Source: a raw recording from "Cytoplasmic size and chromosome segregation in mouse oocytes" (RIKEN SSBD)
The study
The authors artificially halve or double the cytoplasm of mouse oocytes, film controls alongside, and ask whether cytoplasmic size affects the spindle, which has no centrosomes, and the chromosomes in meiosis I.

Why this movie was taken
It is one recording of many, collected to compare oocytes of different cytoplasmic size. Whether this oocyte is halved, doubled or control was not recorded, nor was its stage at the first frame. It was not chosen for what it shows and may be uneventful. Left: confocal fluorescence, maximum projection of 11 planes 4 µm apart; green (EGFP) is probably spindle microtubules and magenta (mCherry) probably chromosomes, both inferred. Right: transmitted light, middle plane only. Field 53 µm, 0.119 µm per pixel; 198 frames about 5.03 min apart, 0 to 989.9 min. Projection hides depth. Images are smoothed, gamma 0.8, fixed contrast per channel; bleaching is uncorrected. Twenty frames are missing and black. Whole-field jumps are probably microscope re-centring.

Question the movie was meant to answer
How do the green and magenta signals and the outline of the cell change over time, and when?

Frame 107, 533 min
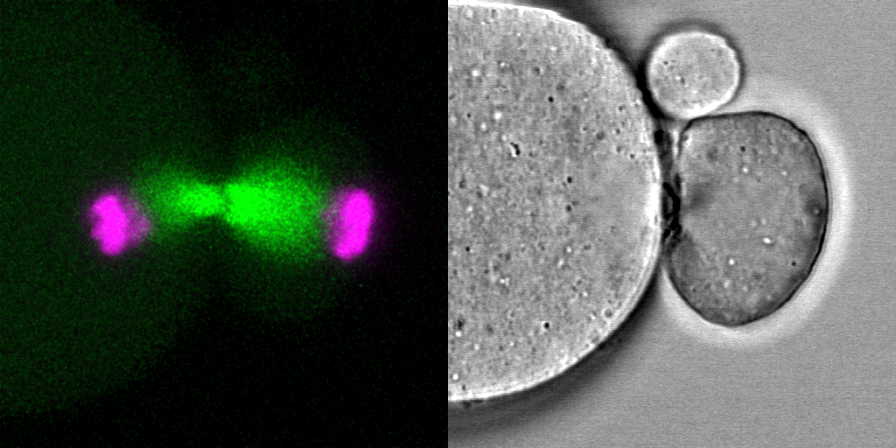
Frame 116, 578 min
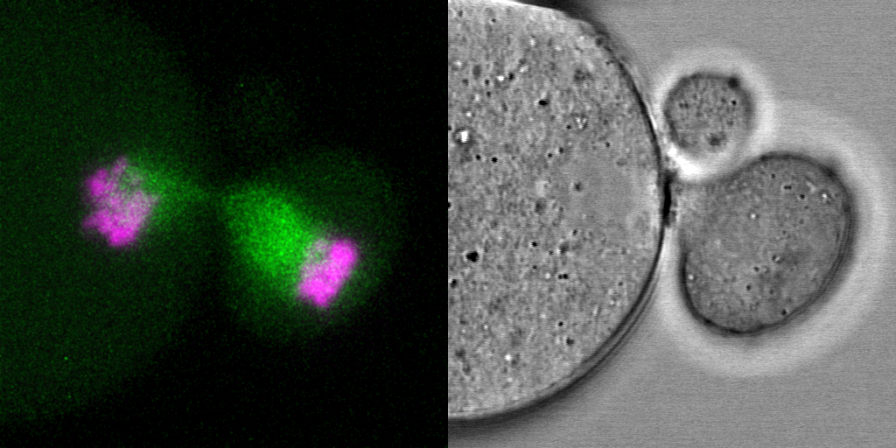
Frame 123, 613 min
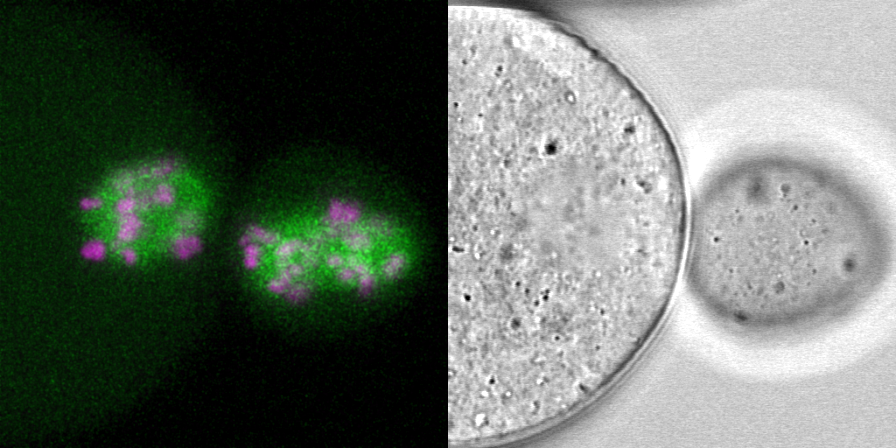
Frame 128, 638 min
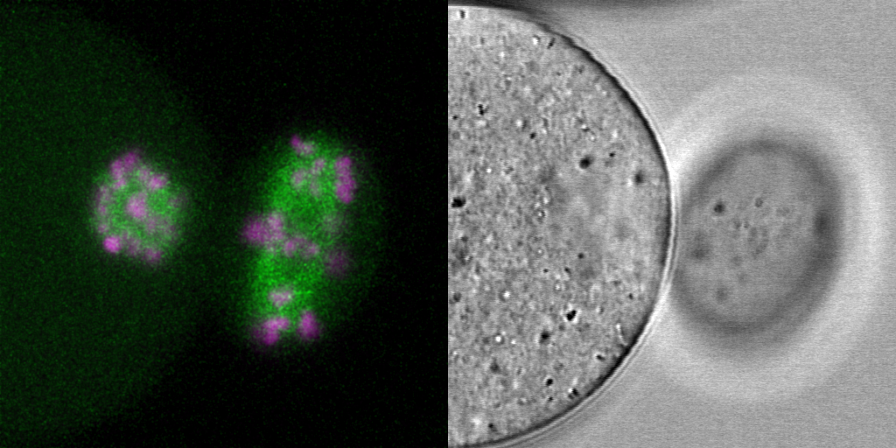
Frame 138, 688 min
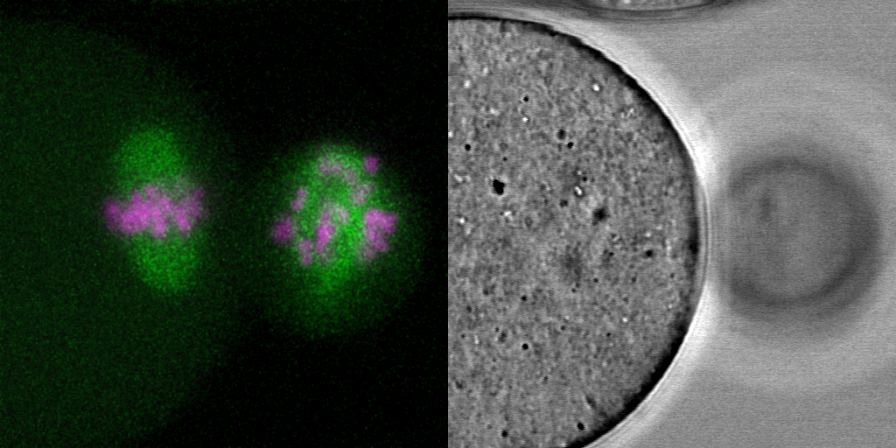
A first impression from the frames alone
The much smaller polar body builds a longer microtubule array than the oocyte's own meiosis II spindle. Seen: the polar body array spans about 22 µm by 613 min, 25 µm by 638 min and 27 µm at 653-663 min, almost the whole long axis of the cell. The oocyte, roughly twelve times larger by a crude estimate, has a 12-16 µm array over the same period and later a 20-22 µm spindle. Established: in many embryos a smaller cytoplasm makes a shorter spindle. Here sister products of one division, with comparable chromosome sets, show the reverse. Inference: length may depend more on inherited microtubule material, or on missing length regulators, than on volume, with the polar body cortex acting as the only stop. Part of the difference may be an end-on view of the oocyte array before 663 min.

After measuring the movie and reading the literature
Small polar body briefly builds the longer spindle
In one filmed mouse egg, the tiny cell cast off at the first division built a microtubule array that for about half an hour was longer than the egg's own spindle ever measured, while the tiny cell itself stretched and then rounded up again as the array shortened.

A mouse oocyte about 53 µm across sheds a polar body about 22 µm across, roughly a twelfth of its volume. Both cells then assemble microtubule arrays around their chromosomes.

What could not be tested comes first. There are no 3D stacks, no stage marker and no perturbation. In no other movie could a polar body and its own oocyte be compared side-on, so the length claim stands on one pair. One available test went against a simple inheritance rule: in 45 of 72 measurable frame pairs the polar body array holds more green signal than the oocyte's and is nevertheless shorter.

The first reader's observation is confirmed. The polar body array lengthens from 13 µm at 593 min to 25.2 µm at 658 min and is the longer one in 15 of 15 readable frames up to 678 min. Much of the contrast at 638-653 min may be viewing angle, because the oocyte array then looks round with a ring of chromosomes. But over the whole movie the oocyte spindle never measures more than 22.0 µm, and the polar body exceeds that in seven readable frames, by up to 14%. Maximum projection shortens a tilted array and cannot lengthen one, though blur adds slightly to both. It can distort signal totals.

The overshoot is brief. The array falls to 10 µm by 719 min, and the polar body is the longer in only 4 of the next 24 frames and none of the last 33. The cell deforms in step: 24 x 20, then 29 x 18, then 23.5 x 22 µm at near-constant volume (r = 0.96 without lag). Whether the array pushes the cell is likely but untested. The cortex is not the only stop, since it yields and the array later shrinks well away from it.

Late in the division the polar body side of the bridge carries more green in 4 of 4 movies, peaking at 1.8 to 2.9 times the oocyte side, or 1.4 to 1.8 times per unit length. Early in ingression the split is nearly even, and the bias falls again in the last frames of L38 and L30. In L38 the bias was not followed by a larger polar body array. Retained material may therefore permit the elongation, but does not by itself set length.

The polar body and oocyte may also be in different states: its chromosomes sit at both tips and the middle. Long polar body arrays, 20-24 µm, occur in L30 and L15.

The nearest opened paper reports that ooplasmic components rather than volume set oocyte spindle size (PMC4728387). The sister-cell comparison was not found in ten searches; the source paper could not be opened.

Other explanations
1. End-on oocyte spindle: explains much of the gap at 638-653 min. It does not explain 7 frames above the oocyte's all-movie maximum. As the whole explanation, 15%.

2. Stage or state difference (PB in a failing or anaphase-like elongation, oocyte in prometaphase II): for, chromosomes lie at both tips and the middle of the PB array and the array then collapses; against, no separation into two sets and no cytokinesis in this movie. About 45% as a contributor; it is compatible with the explanation kept.

3. Inherited microtubule amount sets length (strong form): contradicted by 45 of 72 frame pairs with more signal but shorter; 15%. As a permissive factor it remains open.

4. Missing length regulators in the PB: untested; 25% as a contributor.

5. Cortex as the only stop (reader's version): the cortex yields, and the array later shrinks while the total long-axis gap widens from 4 to over 12 µm. 10%.

6. Cell shape changes first and the array follows: 25%; zero lag cannot exclude it.

7. Threshold, scaling or missing-frame artefact: under 5%; 35% and 50% thresholds agree and the rise and fall span many readable frames.

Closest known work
Nearest, opened: PMC4728387 (Wang 2016). Same: meiotic spindle size in mammalian oocytes follows cytoplasmic components, not cytoplasmic volume (mouse-pig nucleus exchange). Differs: compares two species in stained, staged oocytes; the passages read do not measure a polar body array or compare the two products of one division. What is left as new: in one live pair, the far smaller product transiently exceeds its sister's maximum length, with matching cell deformation; and an unequal late midzone signal in 4 movies.

PMC7341875 (Nampt, opened): spindle length, midzone displacement and division asymmetry; passages read do not measure midzone partition or the later polar body array.

PMC7253481 (Prc1, opened): same laboratory; the search terms returned only author and reference-list entries.

PMC12800424 (opened): DNA-to-cytoplasm ratio in embryos; no first polar body array in passages read.

PMC4094345 and PMC4004590 (Xenopus volume scaling): not in the open collection, known only as cited in PMC4728387.

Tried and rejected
Threshold artefact: same ordering at 35% and 50%. Strong inheritance rule (more signal gives more length): rejected by 45 of 72 frame pairs, although within the PB itself length and signal correlate (r = 0.76). End-on PB to explain its collapse: disfavoured by cell shape at near-constant volume. L38 late cell: not used either way, identity untracked. L30 midzone frames 118-125 in a check had the sides swapped; corrected after viewing and rerun in a check. L15 midzone frame 95 is a mis-segmentation. Late L30 oocyte array (8-16 µm) may be tilted and was not used. My earlier '20% excess' was based on sampled frames; all frames give 14%.

